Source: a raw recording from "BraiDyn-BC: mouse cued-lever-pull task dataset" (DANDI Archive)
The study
25 water-restricted, head-fixed mice were trained over 15 sessions to pull a lever with the right forelimb within 1 s of a tone for water. The collection was made to relate cortex-wide activity to movement and to behavioural change during learning.

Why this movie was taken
It is one excerpt of many, not chosen for its content. Female VGluT1-Cre::Ai162 mouse VG1-GC#122, 154 days old, awake, training day 2. GCaMP6s in excitatory neurons reports population calcium, imaged through the intact skull. Olfactory bulbs top, visual cortex bottom, left hemisphere left. Left panel: blue-excited fluorescence, fixed contrast. Right panel: blue minus violet dF/F against each pixel's 25th percentile, -6.0% (black) to +25.8% (white); some blood-flow signal may remain on vessels. Nine raw frames averaged per frame, about 0.3 s; 0 to 59.4 s; no length scale. Tones at 3.8, 22.2, 56.7 s (successful pulls) and 12.6 s (missed); water at 4.3, 22.3, 56.9 s. Longest pulls 4.2-8.3, 22.2-26.3, 56.8-59.4 s; briefer pulls outside rewarded trials include 0.4, 14.3, 17.8, 28.3, 31.6, 38.2, 43.7, 48.8 and 51.9 s. Licks accompany many pulls. Body movement (session average 1) peaks at 2.9 in 50-52 s.

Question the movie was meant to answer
Does cortical activity change around tones, pulls, licks, water and body movement, and if so where and when?

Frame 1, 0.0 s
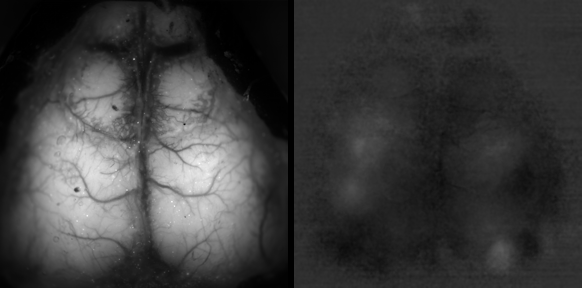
The dorsal cortex of an awake mouse is close to its low-activity state, with only weak, patchy population activity before the first tone and just ahead of a brief pull at 0.4 s. Through the intact skull, both hemispheres lie either side of the midline sinus, behind the olfactory bulbs, and surface veins and arteries cross them as dark, light-absorbing branches. GCaMP6s in VGluT1 excitatory neurons brightens when spiking and synaptic input raise calcium, so each pixel sums many cells and their processes, probably weighted to the upper layers. The sensor decays over hundreds of milliseconds or more, so brief events blur together.

From other work, frontal motor areas, the somatosensory limb and face maps, retrosplenial and visual cortex exchange signals through long-range and callosal axons, while arousal and movement modulate them broadly. The right forelimb is served mainly by the left sensorimotor cortex. The recording asks whether tones, pulls, licks and water engage these areas separately or together, on only the second training day.

Now dF/F is near or slightly below baseline along the midline. It is modestly raised in left lateral, probably somatosensory, cortex, more faintly in right parietal cortex, and in a small right posterior, probably visual, focus. This asymmetry suggests local spontaneous activity rather than a cortex-wide movement response.

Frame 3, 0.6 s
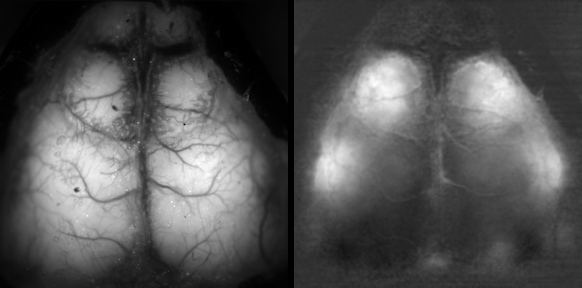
Frontal motor cortex and far-lateral, probably orofacial somatosensory, cortex switch on together in both hemispheres around the brief pull at 0.4 s. Excitatory populations in both zones are already 10-13% above baseline at 0.3 s and reach 16-22% by 0.6 s, so they are recruited together within one or two 0.3 s averages, too coarse to say whether cortex leads the pull. No tone has sounded, so this activity accompanies a self-initiated action.

The response is nearly symmetric, although the right forelimb alone would favour left sensorimotor cortex. Callosal coupling or bilateral movement could explain this. Licking is a good candidate: the lick sensor records a contact at 0.7 s, and in other mice tongue-jaw motor cortex activity ramps up toward lick onset (PMC8285666). Both zones are active before that contact, so movement or motor drive leading up to the lick, not touch of the spout alone, would have to explain them.

Medial parietal cortex rises only slightly, while most visual cortex stays low and the small right posterior focus persists, arguing against uniform arousal. Brightening along the sinus and its branches by 0.6 s is probably residual blood-flow or motion signal.

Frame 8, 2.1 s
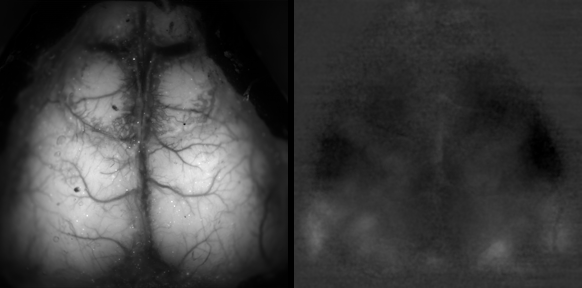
The movement-related activity dies away from front to back. Frontal and far-lateral populations fade quickly after 0.6 s, while a second, weaker territory, probably limb and trunk somatosensory cortex with adjoining parietal cortex, rises on both sides by 0.9 s. It outlasts the frontal response, standing out at 1.2-1.5 s as an oblique band on the left and a broader patch on the right, and has largely gone by 2.1 s. This later stage could be sensory feedback from limb or postural movement, or spread through corticocortical axons; timing alone cannot separate them.

Far-lateral, probably orofacial, cortex then falls below baseline, on the right by 1.8 s and on both sides by 2.1 s. Reduced excitatory drive or local inhibition may explain this, but delayed blood-volume increase, imperfectly corrected, could add to it.

The right visual focus persists and is joined by faint left posterior patches, so posterior cortex follows its own, probably spontaneous, course before the tone.

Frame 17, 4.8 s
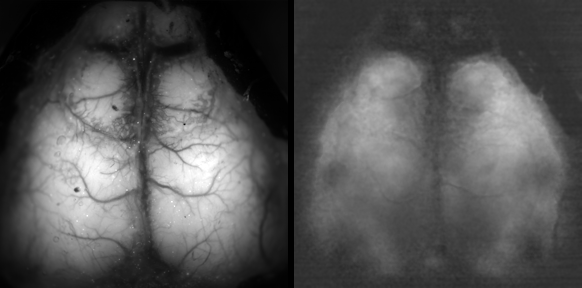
Excitatory populations across most of dorsal cortex switch on together once the mouse pulls at 4.2 s and gets water at 4.3 s. By 4.8 s dF/F is high on both sides, strongest in frontal motor and lateral sensorimotor cortex, and weaker near the midline and in medial posterior cortex. Pull, water and licking, which also starts at 4.2 s, fall too close together to separate, and arousal could broaden the response.

A different pattern comes first. From 3.0 s, before the 3.8 s tone, frontal, midline and posterior cortex rise while paired medial patches, probably limb and trunk somatosensory cortex, stay out of it and read 2-4% below baseline, most deeply at 3.6-3.9 s. The mouse is almost still then (body movement 0.1 in 2-4 s), so absent limb and postural input is plausible. The uncorrected fluorescence there stays close to its own baseline, so most of the negative value comes from the blood-flow subtraction; what is secure is that these populations stay quiet while their neighbours rise.

The tone adds no clearly separate response: left posterolateral cortex strengthens at 3.9-4.2 s, possibly including auditory cortex, but its right counterpart is already bright at 3.6 s, in an average holding only the first 0.1 s of the tone.

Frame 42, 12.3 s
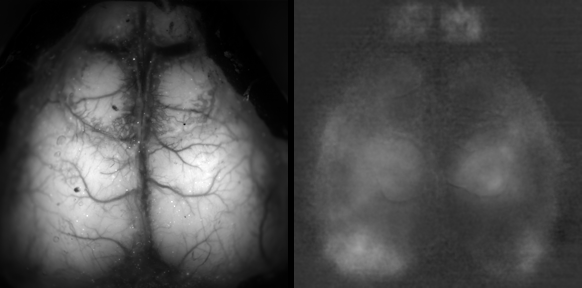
Sustained pulling narrows the broad response to paired medial patches, probably hindlimb and trunk somatosensory cortex. By 6.0 s frontal and lateral populations have dropped, although licking lasts to 6.9 s, while these patches stand out, the left first. They keep climbing and peak at 8.7 s, just after the 8.3 s release and around another brief pull at 8.8 s, when the right is stronger (25% against 21%), so right-forelimb drive alone does not explain them. Posture or bracing feedback is a plausible cause. The bright midline vessel at 7.2-9.0 s is probably residual blood-flow or motion signal.

Activity then weakens and by 9.9 s extends outward into lateral somatosensory cortex. By 11.1 s the medial patches are near baseline and lateral frontal cortex is below it, while left posterior, probably visual, cortex climbs from 10.2 s to about 16% at 11.4 s, with a much weaker right counterpart. Around a single lick at 11.5 s, with no pull or tone, frontal, lateral and medial populations rise again on both sides at 11.4-12.0 s, more on the left, and are fading by 12.3 s. Licking, or movement with it, can therefore accompany broad recruitment without the lever. The visual rise starts a second before that lick and well before the 12.6 s tone, so it answers neither.

The olfactory bulbs rise during the pull, peak near 10.8 s, most strongly on the right, and then fade. Sniffing or odour input to mitral and tufted cells could drive this, but blood flow may contribute.

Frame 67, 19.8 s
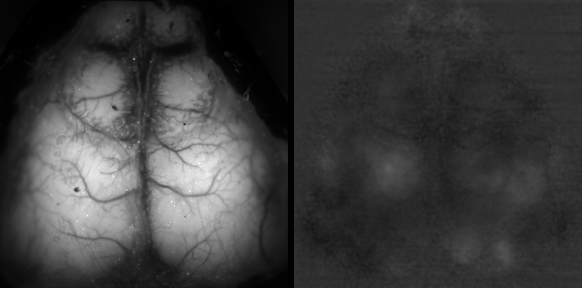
Two brief, unrewarded pulls recruit cortex very differently. The missed 12.6 s tone brings no activation at all: from 12.6 to 13.5 s every population simply continues to decline, and only the paired posterior, probably visual, patches remain weakly active. With the 14.3 s pull and its brief lick contact, frontal and somatosensory cortex rise only modestly, to about 6-11% at 15.0-15.3 s, and the bright sinus is probably residual blood-flow or motion signal.

By 17.4 s, with the mouse nearly still (body movement 0.3 in 16-18 s), oblique bands of somatosensory cortex on both sides are well below baseline, while a left lateral patch, possibly whisker cortex, is active. As before the first rewarded pull, this dip precedes strong recruitment: after the 17.8 s pull, which comes with a longer lick bout, frontal motor and far-lateral, probably orofacial, cortex are bright on both sides at 18.6 s (13-16%). Because no tone or water occurs here, neither is needed for that pattern; more licking or wider movement may explain its strength. By 19.8 s it has collapsed, leaving weak left medial somatosensory, right parietal and right visual foci.

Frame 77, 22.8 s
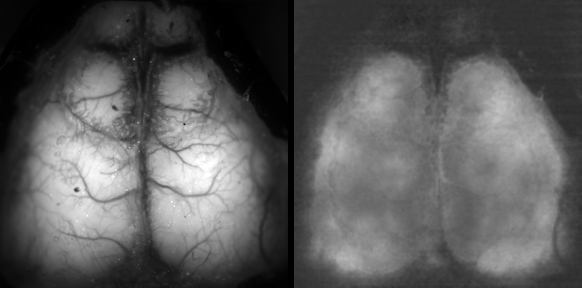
Nearly all of the dorsal cortex is recruited again by 22.8 s, just after the tone and pull at 22.2 s and water at 22.3 s. Both hemispheres are active, strongly in frontal motor, lateral sensorimotor and posterolateral, probably visual, cortex. The tone and pull coincide, so their contributions cannot be separated. Reward, licking and arousal may broaden the response.

Sensorimotor populations first go through their deepest dip so far. It starts on the right at 20.4 s, becomes large and bilateral by 21.3 s, and shrinks to oblique bands by 21.9 s. Recovery is therefore well under way before the tone. Such fast swings favour a synchronous loss of excitatory activity, perhaps during stillness, over slow blood-volume change alone.

Paired visual patches are bright by 21.3 s, so posterior cortex is not part of this dip. This third dip before strong recruitment suggests a recurring state change, not proven preparation. The midline vessel brightening at 22.2 s is probably residual blood-flow or motion signal.

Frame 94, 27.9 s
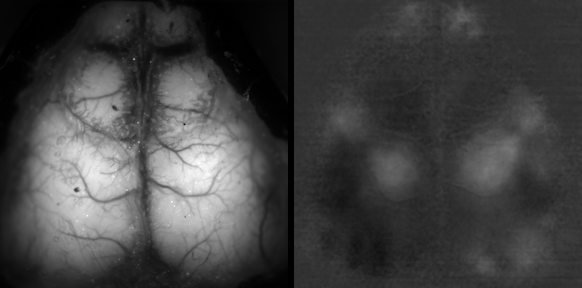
The second long pull repeats the first: cortex-wide recruitment narrows to the paired medial patches, probably hindlimb and trunk somatosensory cortex. They emerge within the broad activity at 23.7 s, the left more strongly, and stand alone by 24.6 s as frontal, lateral and visual populations drop, although licking continues to 25.0 s. This recurrence strengthens the link to sustained pulling or its posture, and the bilateral pattern again fits bracing feedback better than right-forelimb drive alone.

Release at 26.3 s does not end it. Both patches peak at 26.7 s (18% left, 16% right), around another momentary pull, and at 27.0 s they remain strong and the right has spread anterolaterally, which slow sensor decay alone would not produce; that pull or postural readjustment may contribute. By 27.9 s both have weakened, small lateral foci remain, possibly forelimb or face cortex, and left lateral and posterior cortex is below baseline. Visual cortex had already dipped on both sides at 26.1 s; only the right has regained weak foci.

The olfactory bulbs rise again from about 23.1 s, just under a second after water, and persist, so this too recurs, perhaps through sniffing.

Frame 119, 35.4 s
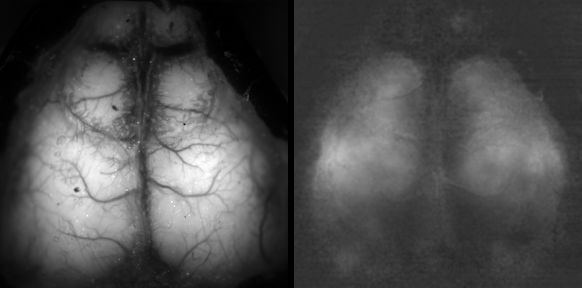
Three brief, unrewarded action bouts recruit different populations. After the 28.3 s pull, the medial somatosensory patches strengthen, especially the right (19% against 10% at 28.5 s), and frontal motor and lateral sensorimotor cortex are active on both sides to 29.1 s, while most visual cortex stays low. By 30.3 s little remains except the right medial patch, and both visual cortices have fallen deeply below baseline. They then reverse, with neighbouring retrosplenial cortex, from 30.9 s and reach 8-11% by 31.5 s, mostly before the 31.6 s pull, so the pull does not start this; rebound excitation, arousal or visual input could. Sensorimotor cortex joins only from 31.8 s, once the mouse pulls and licks; the bright sinus is probably residual blood-flow or motion signal.

After weak medial and posterior activity at 33.0 s, lateral sensorimotor cortex dips on both sides by 34.2 s. A left lateral, possibly whisker or orofacial, zone leads its recovery at 34.5 s, and it is strongly recruited with frontal cortex from 34.8 s, during licks at 34.7-35.0 s and before the momentary pull at 35.1 s; by 35.4 s both sides are active and visual cortex is not. Licking or the movement around it therefore fits this recruitment better than the lever. The olfactory bulbs fade by 34.2 s.

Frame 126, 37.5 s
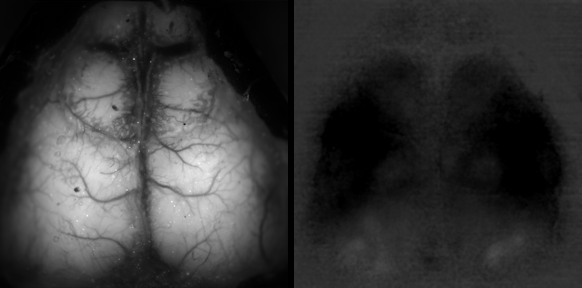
The sensorimotor cortex swings from broad recruitment into a deep bilateral loss of activity within about two seconds. Frontal and lateral populations fade after 35.7 s, leaving a right medial-to-anterolateral somatosensory band at 36.0 s that is gone by 36.6 s.

The dip starts in right lateral cortex at 36.6 s, while left lateral, possibly whisker, cortex stays active until 36.9 s. It spans both sides by 37.2 s, and by 37.5 s it reaches the display floor. Delayed blood-volume increase after the activation could contribute, but the left side's reversal within 0.6 s favours synchronous withdrawal of excitatory drive, probably as movement stops. The medial patches are relatively spared, and paired posterior, probably visual, foci emerge, so this is not global suppression. It precedes the 38.2 s pull, but its link to pulling remains unproven.

Both olfactory bulbs rise briefly from 35.7 to 36.6 s and subside by 36.9 s. With no water listed, a sniff bout fits better than reward.

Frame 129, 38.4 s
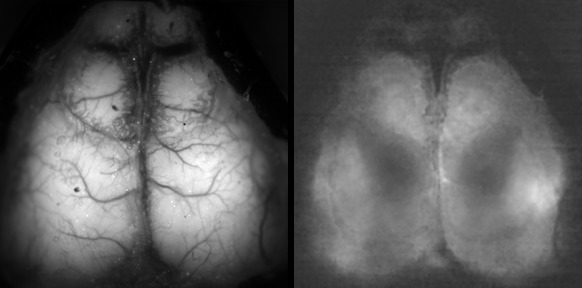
The sensorimotor cortex begins to escape its deep dip before the 38.2 s pull, then is recruited broadly around it. Frontal populations and right posterolateral somatosensory cortex are already recovering at 37.8 s. By 38.1 s medial frontal motor cortex is active on both sides, with a right lateral focus, probably whisker cortex, and a weaker left counterpart. That average may include pull onset, so only the earlier recovery clearly precedes the pull.

The medial-to-anterolateral limb and trunk bands, partly spared at 37.5 s, are now the last to recover: they remain below baseline at 38.1 s and are only modestly raised at 38.4 s. Motor and whisker populations therefore lead, perhaps through whisking or orienting, with limb feedback not yet strong. The brightest focus is in the right hemisphere, so right-forelimb drive does not explain it; left-whisker input might.

Right visual cortex dips at 38.1 s, then joins the broad rise at 38.4 s, consistent with added arousal. The bright midline vessel is probably residual blood-flow or motion signal.

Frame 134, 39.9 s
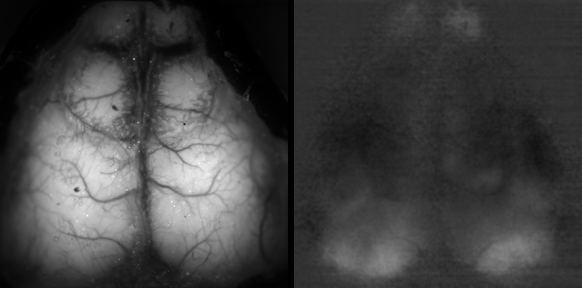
The cortical response to the brief pull collapses from front to back, leaving visual cortex active after sensorimotor drive is withdrawn. At 38.7 s the limb and trunk bands finally fill in, making recruitment almost uniform. This confirms that they lag motor and whisker populations, as limb or postural feedback might.

Frontal cortex then fades steadily and the right whisker focus more slowly. Lateral sensorimotor cortex drops below baseline on both sides by 39.9 s, first visible at 39.6 s. This repeats the earlier post-movement dips; reduced excitatory drive is likely, with blood volume possibly contributing. A small right medial focus, probably trunk or parietal cortex, outlasts its weaker left counterpart.

Visual populations brighten posterolaterally at 38.7 s, spread medially by 39.0 s and remain active on both sides, so they are not simply sharing the frontal decay. Lingering arousal or spontaneous visual activity could sustain them.

The olfactory bulbs rise from 39.0-39.3 s, the right more strongly. No water is listed, so sniffing again fits better than reward.

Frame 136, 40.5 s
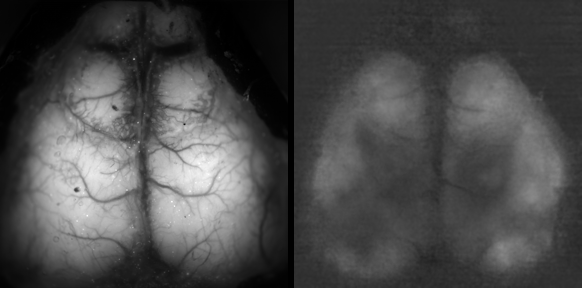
Frontal motor and far-lateral, probably orofacial and whisker, cortex switch abruptly from suppression to joint recruitment on both sides. The sensorimotor dip deepens at 40.2 s, especially in somatosensory cortex, then gives way by 40.5 s. Such a rapid reversal points to returning excitatory drive, since blood volume alone changes more slowly.

No tone or water is listed here, so this dip-then-recruitment sequence again does not require a rewarded trial. The lick sensor and lever both register at 40.9 s, just after this average ends, so motor and face populations are active before the recorded action, as motor drive or early mouth and whisker movement would require. The limb and trunk territories between these zones remain only near baseline, so they again lag or are less engaged.

Visual cortex stays active through the dip, brightening again on the right at 40.2 s, and weakens on both sides as sensorimotor cortex rises; uniform arousal would not produce these opposite changes. The olfactory bulbs fade by 40.5 s, ending their brief, possibly sniff-related rise before the cortical burst.

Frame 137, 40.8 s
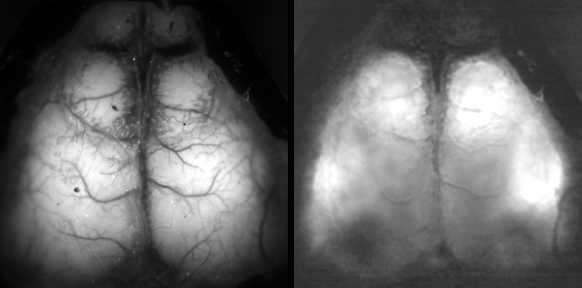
Frontal motor and far-lateral, probably whisker and orofacial, cortex build within one 0.3 s step to one of the strongest bursts so far, about 20-25%, with dF/F reaching the display ceiling in both zones, most extensively on the right. The brief pull at 40.9-41.1 s and a lick at 40.9 s fall within this average, so the burst accompanies a self-initiated action that began to recruit these areas beforehand. Their joint, bilateral rise suggests shared drive to linked areas; licking or whisking with the pull could engage both sides. Fine paired bright and dark vessel edges suggest a very slight brain shift, which fits real movement but makes signal along vessels unreliable. The right-sided bias again does not favour right-forelimb drive.

Limb and trunk somatosensory cortex now rises just as steeply on both sides, from 2-3% to about 15% medially, but from its later start remains below the motor and face zones. Sensory feedback or spread along corticocortical axons could bring it in.

Visual populations do not join: the right posterior focus weakens and left posterolateral cortex stays near baseline, although neighbouring retrosplenial cortex rises. Local withdrawal of drive or inhibition during movement could explain this; uniform arousal could not. The olfactory bulbs are still quiet, as at the start of earlier bursts.

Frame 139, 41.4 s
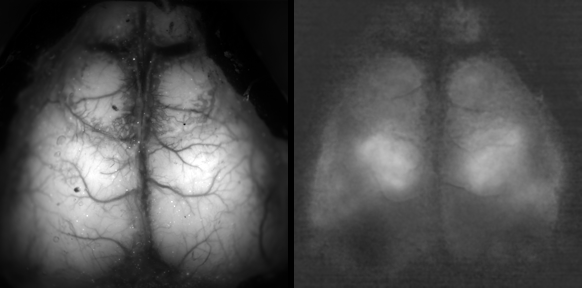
Cortical activity passes from motor and face populations to the limb and trunk somatosensory cortex within 0.6 s. Frontal motor and far-lateral excitatory populations fall sharply by 41.1 s, the right whisker or orofacial zone holding on longest, and are only modestly raised by 41.4 s. GCaMP6s usually clears more slowly, so movement or blood-flow signal may have exaggerated the 40.8 s peak.

The paired medial patches, barely distinct at 41.1 s, then stand out on both sides: compact and stronger on the left, where dF/F climbs again from 12% to 16%, and extending anterolaterally on the right, perhaps toward forelimb cortex. Their rise against the general decline indicates fresh excitatory drive, not leftover calcium. Feedback from a limb or postural adjustment fits this delay, although corticocortical spread could too. The pull lasted only from 40.9 to 41.1 s, so these patches are not specific to sustained pulling and outlive the lever movement, which fits posture.

Visual cortex stays low, with a left posterolateral focus near or slightly below baseline. The right olfactory bulb rises weakly, possibly with sniffing.

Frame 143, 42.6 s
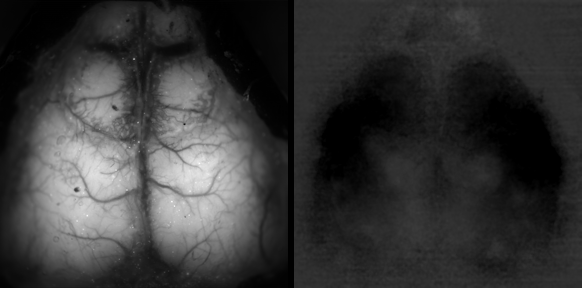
The sensorimotor cortex loses its excitatory drive in sequence, motor and face populations first and limb and trunk populations last. At 41.7 s the paired medial patches stay strong while frontal cortex fades, and the right patch contracts as its anterolateral, possibly forelimb, extension weakens. Right far-lateral cortex is already darkening then. The dip is bilateral by 42.0 s, spreads through frontal cortex by 42.3 s and reaches the display floor in lateral sensorimotor cortex by 42.6 s.

The patches collapse within about 0.6 s after 42.0 s but end only near or slightly below baseline, so this territory is again spared the deepest suppression. Reduced drive or inhibition after movement is likely. Because this dip follows the 40.8 s burst by over a second, a delayed blood-volume increase could deepen it. It comes a second before the 43.7 s pull, which does not prove preparation.

Visual cortex shows only a brief, faint right focus at 42.0 s. The olfactory bulbs peak then, the right more strongly, and fade by 42.6 s, perhaps another sniff bout.

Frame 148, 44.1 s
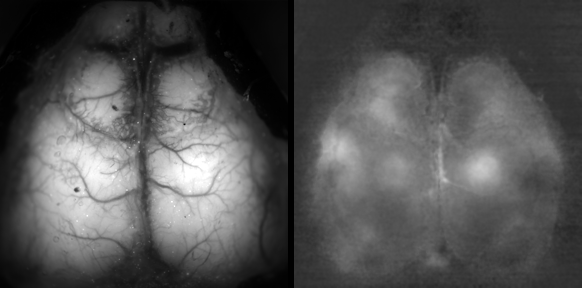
The sensorimotor cortex climbs out of its dip in stages around the 43.7 s pull and lick. Suppression is broadest at 42.9 s, while the mouse is nearly still (body movement 0.3). By 43.2 s paired strips beside the midline, probably retrosplenial cortex, rise with small visual foci while lateral sensorimotor cortex is still low, so posterior midline recovery begins before the pull. At 43.5 s a left lateral focus, probably whisker cortex, emerges, though that average just reaches pull onset.

Recruitment is broad by 43.8 s. The left lateral focus intensifies and extends anterolaterally by 44.1 s, and left frontal motor cortex is stronger than right (11% against 7%). This left bias, unlike the right bias at 38.4 and 40.8 s, fits right-forelimb drive, although right-whisker input could also explain the lateral focus.

The medial limb and trunk patches, still below baseline at 43.5 s, rise with the rest at 43.8 s. By 44.1 s the right focus is stronger than the left, perhaps through asymmetric bracing. The olfactory bulbs dip at 43.5 s and stay low. The bright midline vessel is probably residual blood-flow or motion signal.

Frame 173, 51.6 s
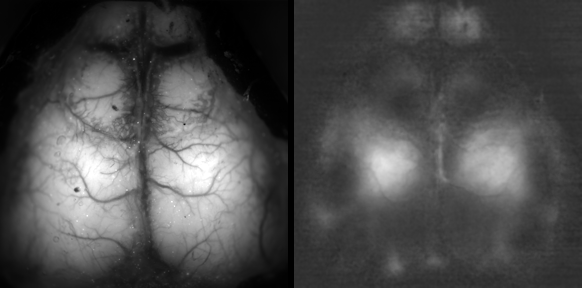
Vigorous body movement drives the cortex through its familiar sequence, from motor and face populations to the limb and trunk somatosensory cortex. The 48.8-49.7 s pull starts with moderate, broad recruitment at 49.2 s, but this keeps building after the last lick at 49.1 s until frontal motor and limb cortex reach 20-23% at 50.1 s, as body movement nears its peak. By 51.6 s only the medial patches remain intense on both sides, the left slightly brighter (18% against 16%). Momentary pulls at 50.8 and 51.4 s fall in this period, so the lever could contribute, but frontal activity keeps falling through them; whole-body movement or posture explains the patches better. Sensory feedback probably sustains them.

After the 43.7 s pull, the same patches had outlasted frontal and lateral activity and were still weakly raised at 46.5 s. A momentary pull at 46.4 s, without a lick, brings no immediate frontal or lateral response. Those zones rise slightly at 47.1-47.7 s, and by 48.0-48.3 s the patches are slightly below baseline while a left lateral, possibly whisker, focus is active. Visual cortex is low too, most deeply on the right, so its independence from these dips is not fixed.

The olfactory bulbs are bright at 45.3 and 51.6 s, each time about a second or more after cortical recruitment peaks, but low at 48.0-48.6 s; sniffing after movement is plausible, with no water listed.

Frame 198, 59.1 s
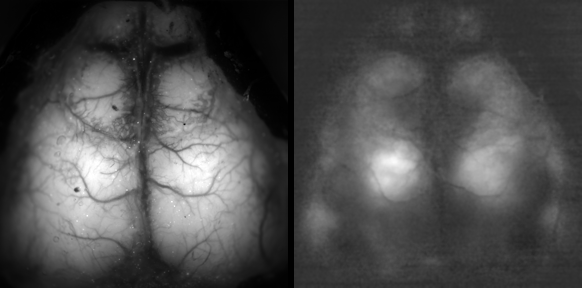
The third long pull largely repeats the first two. After the tone at 56.7 s, pull at 56.8 s and water at 56.9 s, frontal, lateral and limb sensorimotor cortex rise together to about 16-23% by 57.3-57.6 s, but left visual cortex barely joins. Activity then concentrates in the paired medial limb and trunk patches by 59.1 s while pull and licking continue: they hold 20% left and 15% right as frontal motor cortex falls from 17% to 7%, so the narrowing is incomplete. The left patch is stronger from about 57.9 s, as a second or so into both previous long pulls; right-limb input may therefore add to bilateral bracing feedback.

Before this, the 51.9 s pull, with no lick contact, adds frontal and lateral recruitment to the already active patches, strongest on the left at 52.8 s (frontal 11% against 6%), which fits right-forelimb drive. Most of it collapses by 54.0 s, but left lateral to posterolateral cortex, possibly whisker cortex, stays active to about 54.6 s. Somatosensory cortex then dips moderately on both sides at 55.2-55.8 s while the mouse is nearly still. Frontal motor cortex is spared and rises to 6-7% at 56.1 s, before the tone.

Visual activity shifts from left at 55.2 s to right, reaching about 12% at 56.4 s, again before the tone, suggesting local spontaneous drive. The olfactory bulbs, low until then, rise weakly after water, perhaps with sniffing.

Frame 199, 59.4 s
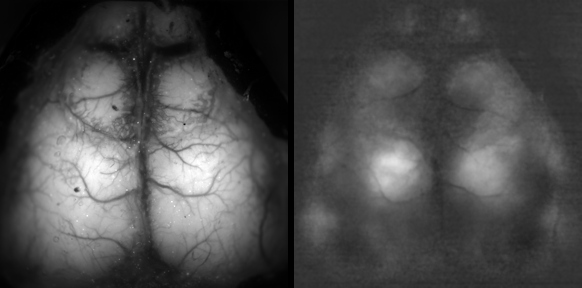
The limb and trunk somatosensory cortex holds most of its activity as the third long pull continues, while frontal motor populations fade slightly further. The paired medial patches ease only a little in 0.3 s: the left remains stronger, and the right keeps its faint anterolateral extension. Continuing limb or postural feedback probably sustains them, and the surrounding decline, although licks continue, completes more of the narrowing seen in both earlier long pulls. Surface vessels darken slightly against the tissue, probably residual blood-flow signal.

The recording ends before release, so the fate of these patches here is unknown. Across the minute, activity clearly changes around movement. The medial patches follow body movement most closely (rank correlation about 0.9 over 2 s periods, against 0.7 in frontal motor cortex and 0.2-0.3 in visual cortex), and sensorimotor cortex drops lowest mostly when the mouse is stillest. Frontal and far-lateral zones often lead, and the medial patches outlast them. Strong bursts occur without tone or water, but next to a pull or lick, so self-initiated action and state are the likely main drivers; the separate effects of tone, reward and licking remain unresolved.

